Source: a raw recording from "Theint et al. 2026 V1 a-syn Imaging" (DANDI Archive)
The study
Lewy body dementias involve alpha-synuclein aggregates in cortical neurons and impaired visual perception. The authors inject the primary visual cortex (V1) of Thy1-jRGECO1a mice with alpha-synuclein pre-formed fibrils, which seed aggregates, or a control solution, and image awake mice through a cranial window over the following months.

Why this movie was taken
It is one of many recordings made to follow spontaneous and visually evoked activity; it was not chosen for what it shows. Mouse 271, awake and head-fixed, 2 months after injection; fibrils or control is not stated. Two-photon imaging of upper-layer V1. Left: jRGECO1a fluorescence, which brightens in neurons and their processes when they fire; it does not report aggregates. Right: same field, dF/F against each pixel's 30th percentile, black 0% to white +85%; faint flickering grain is photon noise. By protocol, gratings drifting in one of 8 directions are shown to the opposite eye for 1 s, then 3 s of gray; onsets and directions are not in the file. Raw rate 10 Hz, 4 frames averaged (0.4 s per frame), 0 to 59.6 s, an excerpt of 1500 raw frames. Pixels 1.1 µm. Rigidly aligned and smoothed; motion in depth remains, bleaching uncorrected.

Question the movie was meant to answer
Which cells and processes in this field change in brightness while gratings are shown, when, and how strongly?

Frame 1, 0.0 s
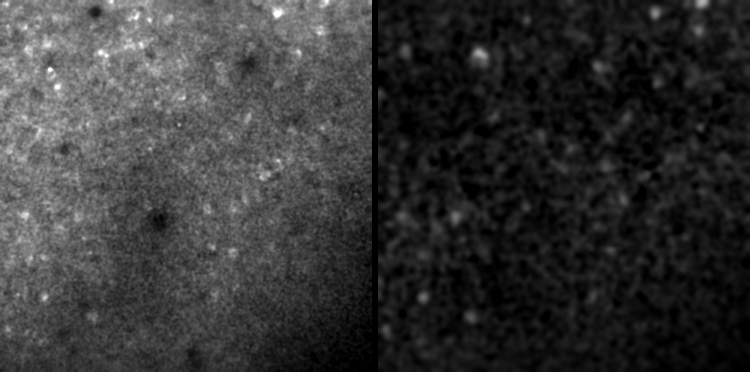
Upper-layer V1 is a sheet of excitatory neurons embedded in a dense felt of dendrites and axons, and in this Thy1 line many of the pyramidal neurons carry jRGECO1a. When a neuron spikes, calcium enters through voltage-gated channels, binds the sensor and brightens it. In Thy1-jRGECO1a mice the visual response halves within about 110-180 ms (PMC6181368), so a 0.4 s frame pools neighbouring spikes and a brief burst can be nearly gone one frame later. Many V1 neurons respond to edges of a preferred orientation or direction, so each grating should recruit only a subset, on top of spontaneous firing and changes with arousal. The recording asks which elements respond and how strongly; whether seeded alpha-synuclein alters this cannot be judged here, since treatment is unstated and aggregates are unlabelled.

Diffuse neuropil fills most of the field, with scattered bright spots that are probably small somata or processes cut in cross-section. The dark round gaps are probably blood vessels, which lack sensor. The tissue is now largely quiet, while one compact, soma-sized element and a few weaker ones stand above the felt, suggesting sparse activity. The faint patches in the close-up barely exceed photon noise. Whether a grating is on is unknown, so none of this can yet be called visually evoked.

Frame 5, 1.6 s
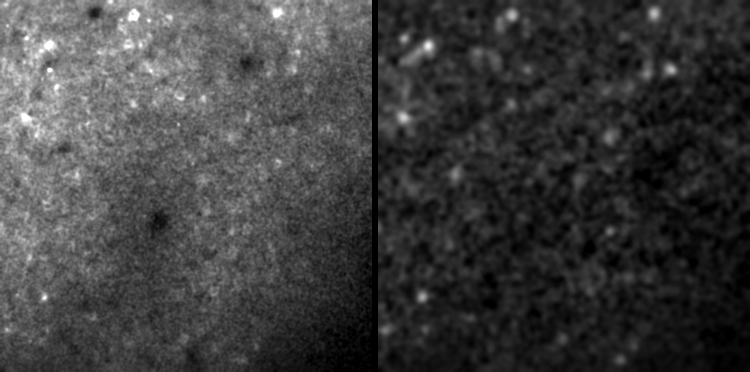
Activity passes from one compact element to a different, sparse set, with a shared rise in the surrounding felt. The soma-sized element active at the start brightens further at 0.4 s, consistent with another spike or short burst, then fades by 0.8 s, when the field is quietest; calcium clearance alone allows that, because this mouse line's signal halves in under 0.2 s. Neuropil lifts from 1.2 s, to about 11% above its resting level by 1.6 s. By then several separate elements stand out, one of which had already begun brightening at 1.2 s, along with a short oblique process ending in a bright spot, probably a dendrite running briefly through the plane. Neuropil pools many dendrites and axons, so its rise would fit shared input from a grating or arousal.

A row of small structures near the centre fades while others sharpen. Either those neurons stop firing as the others start, or the plane shifts slightly. The fixed pattern of cells and vessels stays put, so a large shift is unlikely, but one rise cannot show a visual response.

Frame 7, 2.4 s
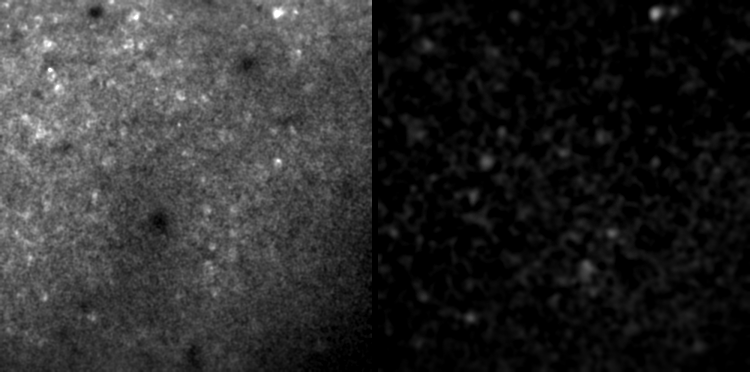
The raised activity lasts through 2.0 s, then collapses across neuropil and most bright elements within one 0.4 s frame. At 2.0 s the oblique process is weaker but still elevated, the felt is about 12% up, and two neighbouring compact elements at the field's edge are among the strongest signals. By 2.4 s the felt is back near rest, and the process and one of that pair are much weaker. The other stays bright, which would fit continued spiking.

The lift runs from 1.2 to 2.0 s, about the length of a 1 s grating, though an arousal fluctuation could last as long. Its synchronous end needs no optical cause: 0.4 s is two to three times the half-decay known for this line, so many processes falling silent together would produce it, and the fixed pattern of cells and vessels does not change. The central row regains contrast as the other elements fade, as neurons that are quiet during the lift would. Some spots at 2.0 s look like small rings, as expected of somata whose nuclei hold little sensor, which strengthens the case that cell bodies are among them.

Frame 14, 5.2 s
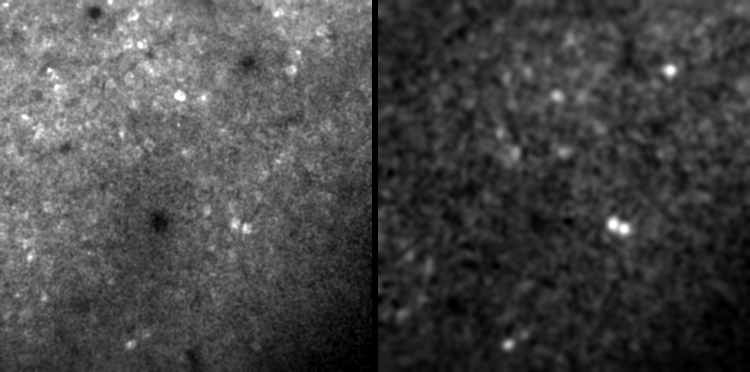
The cortex passes from a quiet state into a strong, shared rise in activity at 5.2 s. Neuropil reaches its lowest level at 2.8-3.2 s. At 3.2 s a few compact elements brighten without a lift in the felt, which would fit isolated spiking. Neuropil is raised at 4.0 s, weaker at 4.4 s, then jumps between 4.8 and 5.2 s from about 5% to 18% above its resting level.

In that last step two adjoining soma-sized elements rise by 70-80% and become the brightest in the field; one was faintly elevated at 4.0 and 4.8 s, so it may have begun firing earlier. Another cell, a clear ring at 4.8 s, brightens and looks filled, while an element that peaked at 4.8 s weakens, so the active set changes.

The jump comes 4.0 s after the previous rise began at 1.2 s, exactly one grating cycle. One upper-right cell joins both rises, but most of the strongest cells are new, as expected if the next grating drifts another way. Common visual drive is now the better guess, with arousal still possible.

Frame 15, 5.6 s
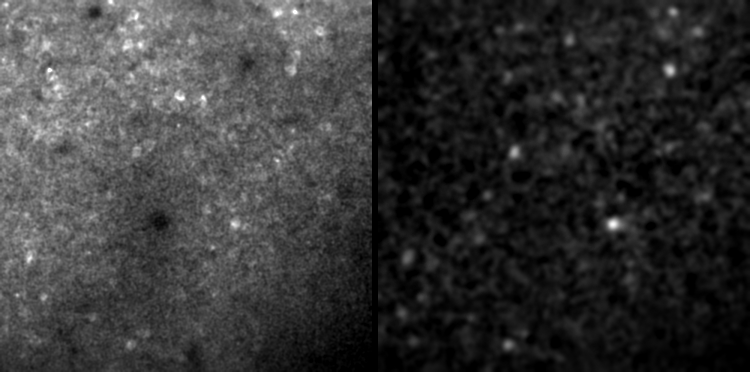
The shared rise slackens within one 0.4 s frame: the neuropil loses about half its lift, from 18% to 8%, while several compact elements stay active above it. The two adjoining soma-sized elements part ways. One remains the brightest in the field at about 80%, consistent with continued spiking, while its neighbour drops from about 70% to under 10% and almost disappears. The strong element nearer the upper edge dims only moderately, from about 80% to 65%, so it too is probably still firing.

The neighbour's loss is what a short burst should leave: after 0.4 s, a signal that halves in 110-180 ms keeps only a tenth to a fifth of its height. Adjacent cells under the same drive therefore differ in how long they spike. A soma left of centre nearly doubles its signal and now shows as a clear ring, so the set is still changing, while a bright upper-centre cell loses its signal. The fixed pattern of cells and vessels stays in place, which argues for firing over refocusing. Persistent somata with a weaker felt would fit a grating that is still on after a strong onset response.

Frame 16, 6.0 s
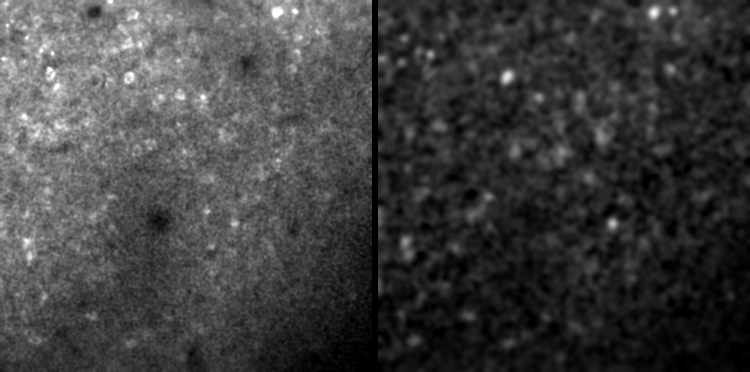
A wider set of cells joins as the neuropil lifts again to about 12%. One upper-left soma doubles from about 30% to 60% and now appears as a crisp ring around a dim nucleus, along with elements at the upper edge. Several other somata sharpen into rings at the same moment. Many of these, including the upper-left ring and an upper-edge cell, were also raised at 2.0 s, exactly 4.0 s earlier, so the same neurons are being recruited at the same point of the grating cycle.

The brightest cell at 5.6 s dims only slightly, the strong element below the upper edge falls to about half its peak, and the ring left of centre loses about half its signal, each consistent with firing that slows. The central row is at its lowest, again while the other cells are brightest, which suggests that its neurons are quiet when the grating drives the rest.

With the neuropil rising again so soon, the dip at 5.6 s was a pause within one episode rather than its end. A staggered response of onset cells and later cells to one grating would look like this.

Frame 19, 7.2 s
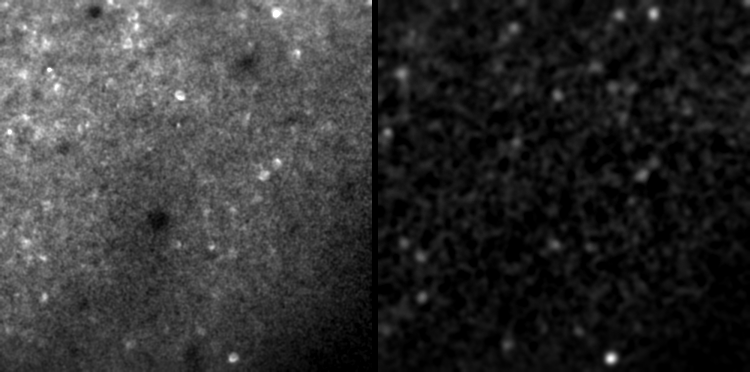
A new group of neurons carries the activity through 6.8 s, then the network quiets by 7.2 s while one cell becomes active alone. At 6.4 s one of two adjoining soma-sized elements right of centre jumps from its floor to about 70% above baseline, and its neighbour only faintly; by 6.8 s the neighbour has joined it. Two smaller elements below, also recruited at 6.4 s, hold or weaken slightly. These cells belong to the oblique row that stayed dim from 5.2 to 6.0 s, so they start firing about 1.2 s after the shared rise began, when a 1 s grating would just have ended. A response to offset, or release from suppression, is plausible; an arousal wave is another.

The ring prominent at 6.0 s fades in steps, to about 36% and then 14%, as calcium would clear after firing. The felt stays raised at about 14% through 6.8 s and falls to 5% by 7.2 s, so the pair's dimming probably reflects the end of a shared bout.

As the neuropil drops, a soma near the lower edge, faint at 6.8 s, rises beyond 100%, suggesting spiking outside the shared lift.

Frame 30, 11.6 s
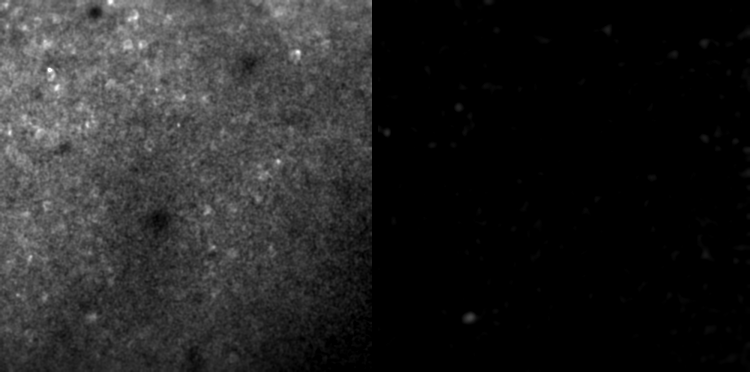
The network recruits changing subsets of neurons and reaches its richest activity at 9.2-10.0 s, before fluorescence falls across the whole field by 11.6 s. The soma that fired near the lower edge fades over about a second, while another in the upper centre peaks at 8.0 s. Further right, one cell climbs steadily from 8.4 s to 10.0 s, suggesting repeated spiking. At 9.2 s the felt lifts again and a central cell doubles in brightness; one below centre peaks at about 120% at 9.6 s and halves by 10.0 s, resembling a decaying transient.

This is the third recruitment in a row to begin on a 4.0 s spacing, after 1.2 and 5.2 s. Such regularity matches the grating cycle and is hard to ascribe to arousal.

From 11.2 to 11.6 s nearly all the tissue sinks below its own baseline, about 10% under its usual brightness. Cells, felt and fine structure dim in the same proportion and nothing changes shape, so a depth shift is unlikely. Less light reaching or leaving the tissue, perhaps through blood absorption, fits better than lost firing alone. One lower-left soma stays elevated.

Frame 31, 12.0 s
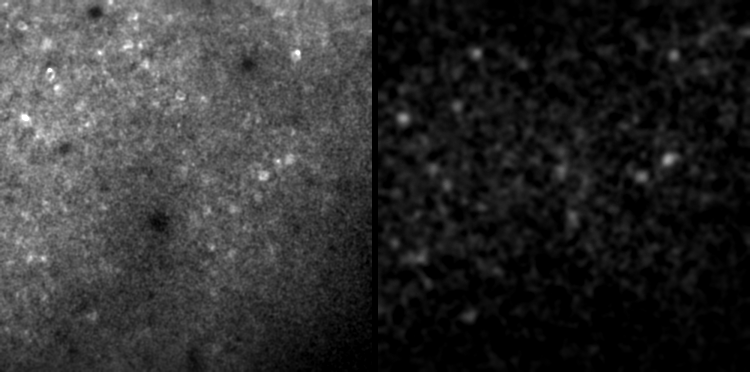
The sheet returns to roughly its baseline within one 0.4 s frame, and a sparse set of somata rises above it. The neuropil recovers broadly but without a clear lift, so there is little sign of strong shared input. So fast and even a rebound supports the view that the 11.6 s dip was largely a change in light rather than a network silence.

The strongest cells include one near the left edge and two close together right of centre, brighter in fluorescence as well as in dF/F. The pair belongs to the oblique row that was dim during the earlier recruitments, and it becomes active in the pause between them. Calcium can rise this fast after a few spikes. A soma at upper left shows more clearly as a ring than before, but the fixed pattern of cells and vessels agrees as well as in other frames, so new firing is the simpler reading. The lower-left soma weakens while its surroundings recover, as expected if its spiking has stopped and calcium is clearing.

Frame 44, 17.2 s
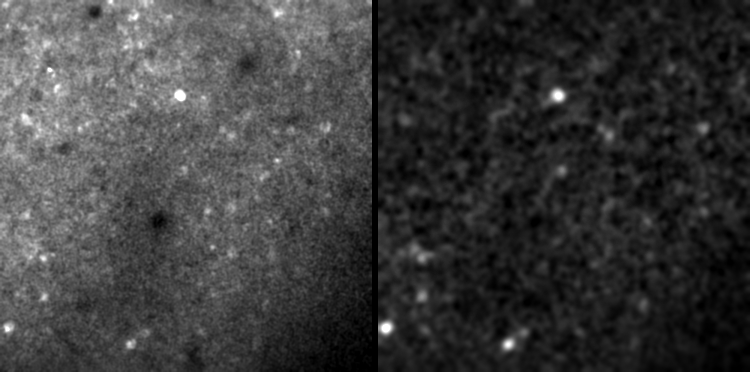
Different neurons fire in different parts of a regular 4 s cycle, and the felt lifts again by 17.2 s. A recruitment begins at 13.2 s, with a small lift in the felt and somata scattered across the field, one central-right cell doubling by 14.0 s. Another begins at 17.2 s, with the felt about 11% up. With those at 1.2, 5.2 and 9.2 s, five in a row keep exact 4.0 s spacing, so these are most likely responses to the gratings.

A central soma does the opposite: it is up by about 110% at 12.8 s, at baseline at 14.0 s, above 80% for most of 14.8-16.4 s, then fading at 17.2 s. It fires in the gray interval and stops when other cells respond, as a neuron suppressed by gratings would. A lower-edge soma fires briefly at 14.4 s, just after a grating would end.

The upper-centre cell that dominates now was also bright at 14.4-14.8 s. In between it stayed visible as a dim ring, so its return looks like renewed calcium entry. Right of centre, closely spaced somata take turns, as neighbours sharing some input but spiking separately would. Two somata near the lower-left and lower edges join as the felt rises.

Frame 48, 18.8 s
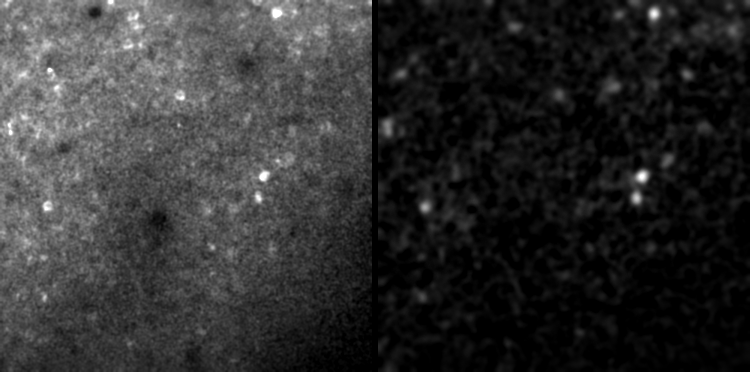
The response begun at 17.2 s breaks up into a relay of brief single-cell transients, and the neuropil sinks to a quiet state by 18.8 s, lowest across the lower half of the field. The edge somata that joined at 17.2 s weaken at 17.6 s and are nearly gone by 18.0 s. A lower-left soma then peaks at 17.6 s and fades over about 1 s, while a neighbour and an adjoining pair further up peak at 18.0 s. Cells peaking at different moments within about 1 s could reflect the grating's bars sweeping across different receptive fields, or cells that differ in onset and sustained firing.

A soma at the upper edge brightens from 17.6 s and stays active, suggesting sustained or repeated spiking. The upper-centre cell falls by steps from about 55% to 25% and 10% while remaining a dim ring, a pace that this line's fast sensor decay easily allows.

As the felt quiets, two closely spaced somata right of centre become strongest; the lower one was also raised at 18.0 s. The upper one was at baseline throughout the response and reaches about 60% only at 18.8 s, so it again fires in the pause.

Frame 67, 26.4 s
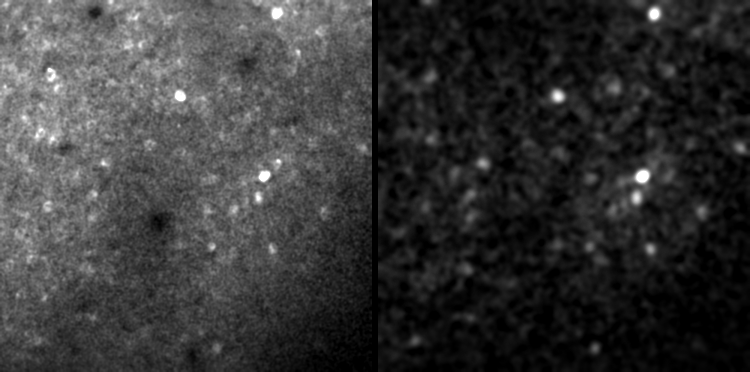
Two more grating-timed responses cross the field, at 21.2-22.0 and 25.2-26.0 s, with neurons active in the pauses between them and a field-wide dip at 23.2 s. At 25.6 s a central cell more than doubles and one below centre rises by about 80%; both were the leading cells at 9.2-9.6 s, 16 s earlier. Four grating steps later the same cells answer, as orientation-tuned neurons would if eight directions ran in 45-degree order and the same bars now moved the opposite way. An upper-left soma, strong throughout 21.2-22.0 s, also responded at 6.0 s.

The upper soma of the pair right of centre keeps to the pauses: strong at 19.2, 22.4 and 24.0 s, low at 21.6-22.0 and 25.2-26.0 s, and the brightest cell at 26.4 s. Its lower neighbour is quiet from 21.2 s and climbs again from 25.6 s, so the two share only some episodes. The upper-centre soma peaks at 21.2 and 26.4 s. A left-of-centre soma fires at 22.4 s and decays.

At 23.2 s everything dims evenly by about 10% with no change in cell outlines, like the dip at 11.6 s and probably optical or vascular in part.

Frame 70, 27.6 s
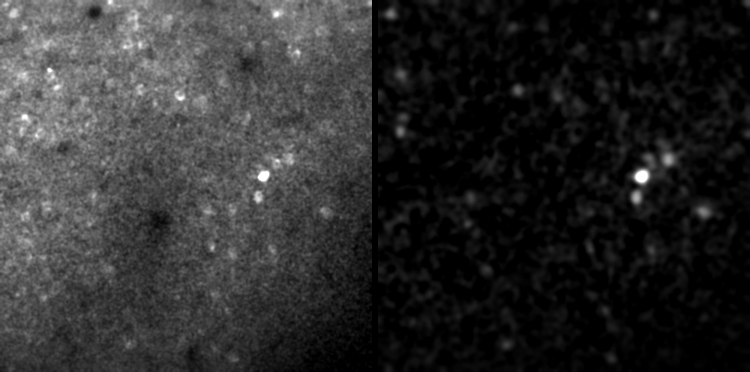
The broad recruitment winds down into sustained activity in one neuron, as the neuropil falls by 26.8 s and stays low. The upper soma of the pair right of centre remains about 80% above baseline throughout, which over 1.2 s suggests continued or repeated spiking rather than one decaying transient. It was almost silent at 26.0 s, while the grating-timed cells were active, so this is another bout in the pause. The upper-edge cell instead fades by 27.2 s. The upper-centre soma peaks at 26.8 s, then loses most of its signal by 27.6 s while remaining a visible ring; both declines would fit spiking followed by calcium clearance and sensor decay.

The pair's lower soma drops from about 65% to 20% at 26.8 s, nearly vanishes at 27.2 s and returns to about 50% at 27.6 s. Its fast losses are within reach of this line's sensor decay, and its neighbour holds steady a cell's width away, so separate spiking is likelier than a moving plane. A soma further right peaks at 26.8 s and persists more weakly, suggesting that activity outlasts the shared lift in a few cells.

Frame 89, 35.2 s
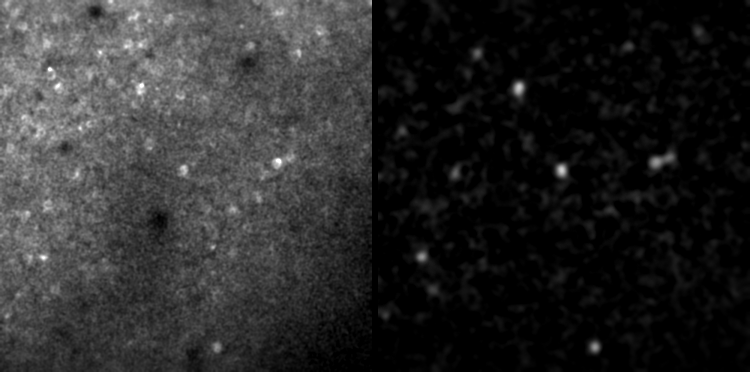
The network moves through small active groups in step with the 4 s cycle, with its lowest felt at 30.4 s. The upper soma of the pair right of centre loses nearly all its dF/F by 28.8 s and fires again at 30.8-31.2 s, in the pause, without its lower neighbour clearly joining. This is a further bout and supports partly independent firing.

Upper-left and upper-edge cells lead at 29.6-30.0 s, the time expected for a grating response, though a weak one. The felt dips at 30.4 s and lifts at 30.8 s. Another weak response comes at 33.2-34.0 s: a left-side soma brightens in place to about 45% as a clear ring, and the upper-edge cell is active again.

The strongest event follows. A lower-edge soma, quiet until then, rises by about 125% at 34.4 s and is still strong at 35.2 s. The same cell fired at 14.4 and 22.4 s, also about 1.2 s after a recruitment began, so it probably responds as a grating ends. By 35.2 s a central soma, silent during the response, is strong again with neighbours beside the former pair, over quiet neuropil.

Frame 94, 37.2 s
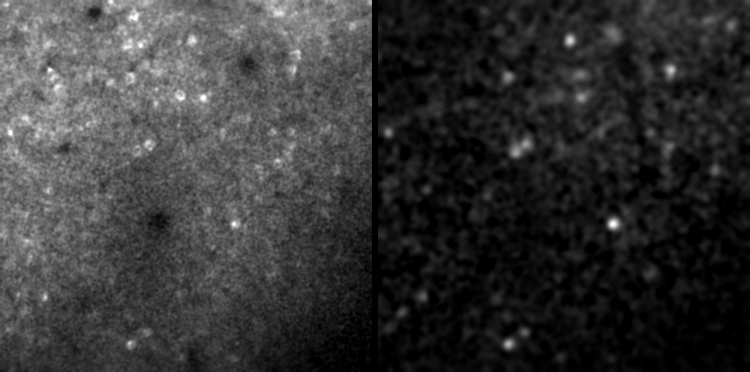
The sparse bout at 35.2 s dies away into a quiet spell, then many neurons and the felt around them rise together within one 0.4 s frame at 37.2 s. The central soma stays strong at 35.6 s and fades through 36.0 to 36.8 s, then is silent as the rise begins, its usual counterphase. The upper-left soma fades faster, as a shorter burst would.

At 37.2 s the neuropil lifts most in the upper half, and the active set is largely the one seen at 5.2-5.6 s. The soma right of and below centre doubles again, after 31 s with little response; a lower-edge cell, two upper cells and one of an adjoining pair left of centre also return. The interval is 32.0 s, eight grating cycles, which is one full round of eight directions if they run in a fixed order. Arousal or a returning focal plane would not be expected to recall the same neurons on that schedule. This is therefore good evidence that the grating drives them, and that the doubled soma prefers one direction, since it barely responded to the other seven.

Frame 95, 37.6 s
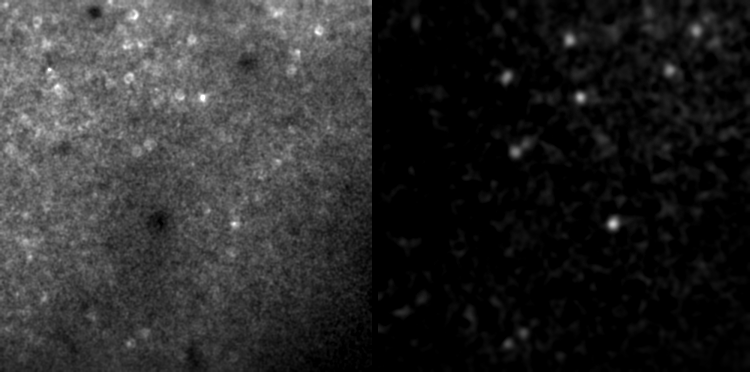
The shared rise proves brief in the felt but outlasts it in individual neurons: within 0.4 s the neuropil drops to near baseline, while most of the somata recruited at 37.2 s stay active. The soma right of and below centre falls only from about 100% to 90% and two upper cells dim modestly, which with so fast a sensor means that they are still spiking. A soma above centre becomes brighter and more compact, and an upper-left soma climbs to about 50%; the upper-left cell was likewise late at 5.6-6.0 s. The order of recruitment, not just its membership, thus repeats after 32 s, including the pause in the felt.

The fall is uneven, deeper over the left and lower field and shallower toward the upper right, where another cell appears. A left-edge cell disappears and the stronger lower-edge soma loses most of its signal, as brief bursts would in 0.4 s. Within the adjoining pair, one soma stays bright while its still-visible neighbour weakens, hinting at different spike timing. Cell outlines elsewhere keep their places, so the plane need not have moved.

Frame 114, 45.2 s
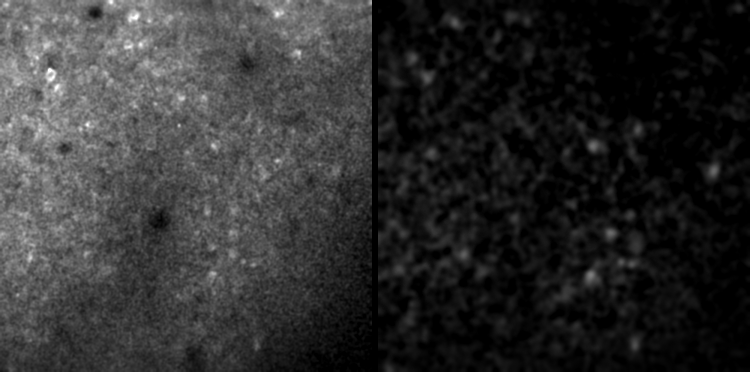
The network falls quiet after the shared bout, answers another grating at 41.6 s, then recruits a different set in the pause. At 38.4-38.8 s the whole field dims evenly by about 10% with cell outlines unchanged, so again a change in light or blood absorption is likelier than refocusing. By 40.0 s the signal has mostly returned but no neuron is strongly active, which makes a real lull credible.

At 41.6 s a soma below centre rises by about 120% and one above it, right of centre, by about 70%, with others at the upper edge. These two led at 9.2-9.6 and 25.6 s as well, 32 and 16 s earlier, so they respond at every second half-round of gratings, as orientation-tuned cells would if directions run in order.

By 42.8 s a left-of-centre soma doubles, joined by one at the lower left, and the row right of centre brightens, all in the gray interval. By 44.0 s activity is sparse. At 45.2 s, the next grating time, the left and lower neuropil lifts slightly with weak somata and a weakly brightened upper-left ring; though faint, the active set resembles that of 13.2-14.0 s.

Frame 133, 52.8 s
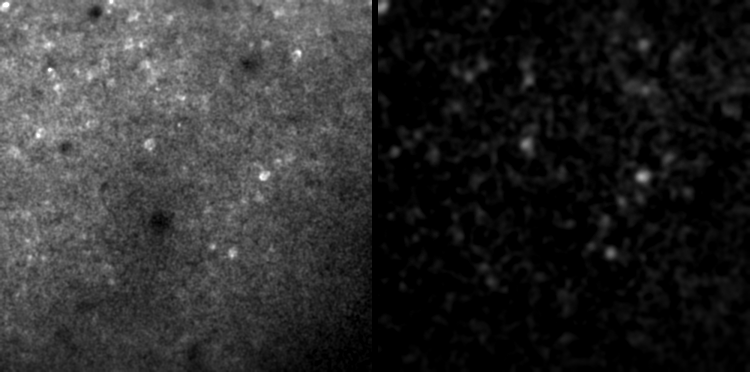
The network shows small bouts of activity, a clear grating-timed response at 49.2-49.6 s, then the deepest dip so far and a sparse recovery. At 46.4 s a lower-edge soma fires, again just after a grating would end, while the upper and right neuropil lies below baseline. By 47.6 s the felt has recovered, and an upper-left soma and a lower-left group take over, fading or shifting by 48.8 s.

At 49.2-49.6 s the felt lifts about 6%. A lower-edge soma, an upper-centre soma and, at 49.6 s, a lower-left soma at about 100% lead, with a left-side cell. The lower-edge, lower-left and left-side cells answered in the same order at 17.2-18.0 s, 32 s before, another repeat of one round of gratings.

From 50.4 to 51.2 s the whole field dims by up to 14%, cells and felt alike, with all outlines in place. Depth is therefore a poor explanation; reduced light or greater blood absorption fits, perhaps with less firing.

At 52.8 s a soma right of centre, active at 46.4-46.8 s, has a second bout in the pause. An upper-right soma loses dF/F while remaining visible, as expected when calcium clears.

